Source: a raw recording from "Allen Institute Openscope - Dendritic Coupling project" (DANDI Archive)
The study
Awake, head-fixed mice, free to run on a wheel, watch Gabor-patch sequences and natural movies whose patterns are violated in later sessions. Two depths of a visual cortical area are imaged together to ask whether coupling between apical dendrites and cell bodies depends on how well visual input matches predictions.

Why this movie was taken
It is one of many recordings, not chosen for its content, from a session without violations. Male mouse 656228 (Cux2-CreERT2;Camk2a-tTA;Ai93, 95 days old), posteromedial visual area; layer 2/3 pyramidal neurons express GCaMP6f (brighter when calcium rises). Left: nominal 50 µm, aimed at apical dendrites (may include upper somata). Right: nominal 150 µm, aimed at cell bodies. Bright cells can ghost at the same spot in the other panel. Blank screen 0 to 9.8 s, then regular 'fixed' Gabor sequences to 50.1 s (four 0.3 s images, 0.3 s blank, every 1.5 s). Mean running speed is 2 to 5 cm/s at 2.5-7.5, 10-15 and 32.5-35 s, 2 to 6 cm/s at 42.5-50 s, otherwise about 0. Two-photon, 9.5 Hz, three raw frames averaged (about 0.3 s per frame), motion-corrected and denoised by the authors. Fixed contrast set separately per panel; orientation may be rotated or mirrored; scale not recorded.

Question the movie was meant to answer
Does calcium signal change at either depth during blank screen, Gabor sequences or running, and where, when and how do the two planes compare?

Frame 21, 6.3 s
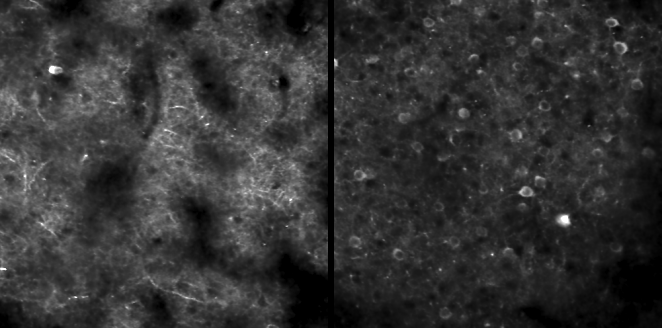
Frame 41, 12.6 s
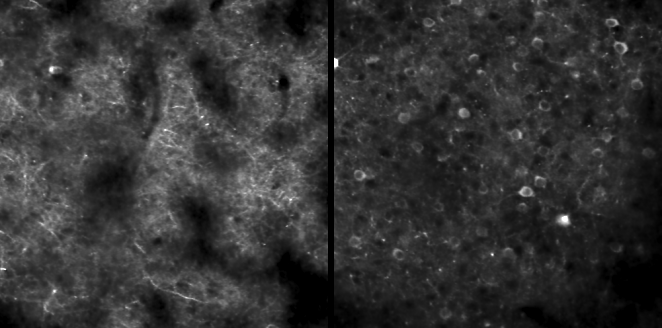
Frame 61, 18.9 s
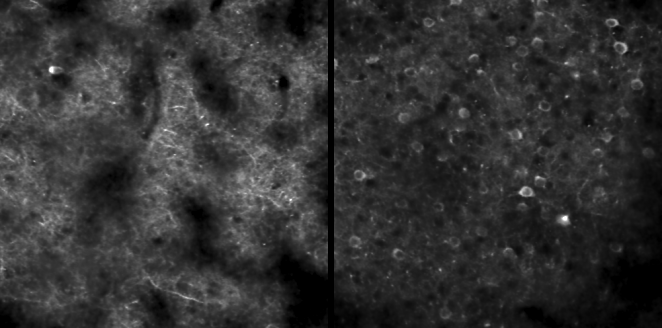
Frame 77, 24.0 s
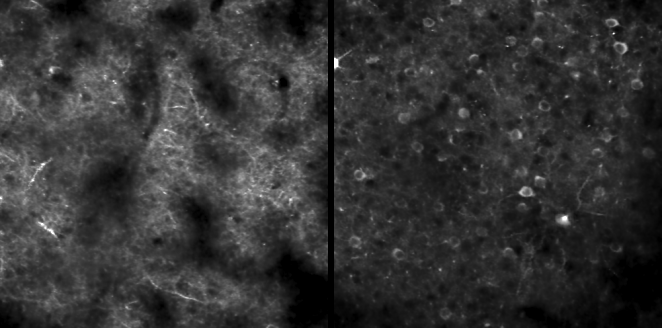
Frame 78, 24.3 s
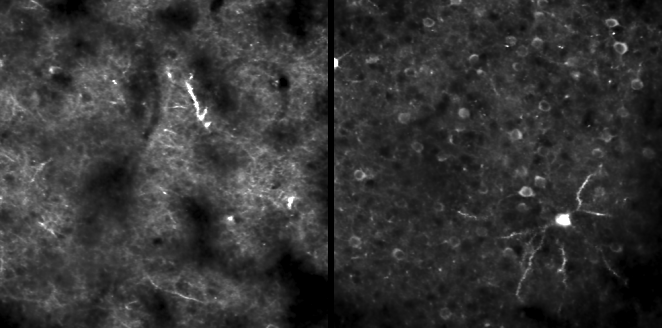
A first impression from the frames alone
Spatially repeatable multi-step sequence around running, with a third step not described in the notes. The edge-soma group fires near 4.1, 12.0, 33.1 and 43.8 s. The same second-step puncta follow: one beside the vessel shadow, structures at the tissue edge and one deep punctum are seen at 5.7, 34.4 and 45.1 s, with fainter members near 11.3-12.6 s. After the last two events a third step also repeats. The short dendritic stretch by the small vessel and one punctum right of the central gap are lit at 35.6 s and again at 45.7-46.3 s, about 2 to 2.5 s after the edge soma. The same places lighting in the same order in separate bouts could reflect an ensemble trajectory at running onset (inference). Axial brain movement during running could instead bring the same small structures into focus in a fixed order. It would less easily explain the large somatic transients.

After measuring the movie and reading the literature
A few cells light in order around running
In one 50-second movie of mouse visual cortex, a few cells and fine processes lit in roughly the same order in four running bouts, but the late step was probably one cell or axon seen in only two of them, and the order was not seen in another running movie of the same mouse.

Tests that are missing or came out against the claim come first. A true repeating sequence needs many bouts, fine running onsets and an axial reference; none is available. The later running movie of this mouse shows the order in 0 of 3 bouts. The third step appears in 2 of 4 bouts. The all-unit order test fails when units are shifted independently (p=0.13) and the order disappears without the named units.

What is seen: two deep cells open each round. The round soma peaks at 4.1, 9.8, 11.7, 33.1 and 43.8 s; the edge soma also at 24.0 and 29.9 s, when the mouse was still. They are therefore not tied to running. Small structures near the vessel shadow, the tissue edge and one deep spot then rise together (r 0.78-0.87), in 4 of 4 bouts and not outside them. The edge soma leads them in 4 of 5 onsets; one onset is simultaneous and one is a single frame later, so this order sits near the time resolution. The third step, a beaded stretch and four puncta with one shared time course (r 0.88-0.96), peaks near 35.3 and 46.0 s, 2.0 s after the edge soma both times, and is absent in bouts 1 and 2.

What is inferred: spots sharing a time course are probably one cell each, and the third is possibly an axon. The steps then reduce to about three to five units in one mouse.

Could processing have made this? Three-frame averaging and denoising blur times by about 0.3 s or more and could create or hide one-frame lags between the first two steps. They would not readily place a bright unit 2 s later in two bouts and nowhere in two others. Fixed contrast clips the edge soma, which affects amplitude more than onset. The 50 s excerpt limits the count and favours chance patterns. Focus change is unlikely as the main cause but is not excluded: the shallow image changes slightly at the late events, while the step-3 sites are dim in references from nominally 2 um deeper and 8 um shallower.

In the same field, same day, without running, the round soma still fires while the later steps stay silent. That fits movement- or arousal-linked cells with different delays better than a chain set off by the first cell, but cause and mechanism are untested.

No source paper was found. The nearest opened paper, PMC8376248, already reports repeated sequences in superficial visual cortex. I score this as an ordinary, small-sample new case of a known kind.

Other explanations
1) Chance alignment of sparse units, or a pattern picked after viewing (about 20%). FOR: two step-3 events, p=0.06-0.08; all-unit order p=0.13; windows chosen after viewing; no repeat in 2 movies. AGAINST: step 2 in 4 of 4 bouts; edge leads step 2 at all five thresholds.
2) Linked ensemble trajectory, one step helping trigger the next (about 10%). FOR: equal 2.0 s edge-to-step-3 lag in 2 of 2; edge leads step 2 in 4 of 5. AGAINST: step 1 occurs without steps 2 and 3; one simultaneous onset; order gone without the named units.
3) Axial movement (about 7%). FOR: shallow quiet-pixel correlation falls from 0.96 to 0.93-0.94 at frames 113 and 143-147; shallow residual at frame 113 correlates 0.44-0.48 with those at 143-147; deep projection on the deeper reference correlates with running (r=0.58). A small focus change is not excluded and there is no z-stack. AGAINST: projection coefficients are 0.04 or less; step-3 sites are dim in medians from nominally 2 um deeper and 8 um shallower (up to 42, against 59-102 at events); step 3 absent in bouts 1 and 2.
4) Gabor response (about 5%). FOR: step-3 onsets at 1.19 and 1.41 s of the 1.5 s cycle. AGAINST: 2 of about 27 sequences; first round of steps 1 and 2 is on a blank screen.
5) Display, averaging or denoising (about 3%); see full report. Crosstalk explains the shallow copy of the edge soma at (0,61) (inference), not steps 2 and 3.

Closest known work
Nearest: PMC8376248 (passages opened), layer 2/3 pyramidal cells of awake mouse visual cortex. The Fig. 4 supplement 3 caption and text report temporal sequences (seqNMF, about 1 s windows) that persist across days; Fig. 1 supplement 4 shows cells positively and negatively correlated with locomotion. Same: repeated activation order. Different: somata, longer recordings, and no running-triggered order in the passages read. Left as new here: only PM, two depths, fine processes and a 2 s late step seen twice. Its abstract also says fewer than half of neurons stay active across two sessions, which could explain absence in the later movie.
PMC8967903 (passages opened): diverse running tuning in Allen data including PM, net negative correlation often in PM during stimuli; no order.
PMC6974354 (passages opened): branches of one layer 5 tuft are almost always coactive regardless of running; supports grouping coactive spots, but layer 5 V1.
PMC5946730 (passages opened): cites earlier work on stronger modulation at locomotion onset; V1, no order.
PMC11281783 (abstract only): cholinergic axons signal locomotion state; a different axon type, not expected to be labelled by this line.

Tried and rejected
Broad population trajectory: 295 active spots gave 83 clusters, only 14 active in two or more bouts and 3 in all four; not significant against independent shifts. Axial motion as main cause. In-plane motion. Repeat in other movies: step-1 and other left-side structures were detected in both by the same measurement, so the method worked, but sites in rec_15984994 match poorly. Isolated peaks near single step-3 sites were seen in rec_15984946 (34.4, 49.5 s near st2) and rec_15984994 (25.8 s at (283,174), 29.3-29.6 s at (277,156)); never as a group. In a check the (319,87) patch was centred 5 px to the left; its single-frame peaks (47.3 s; 19.5-19.9 s) are not at the step-3 site, which reached z 2.1 and 6.0 in a check. Seed maps for the stretch were noisy.
Not possible here: full-session test, fine running onsets, pupil, z-stack, undenoised data.

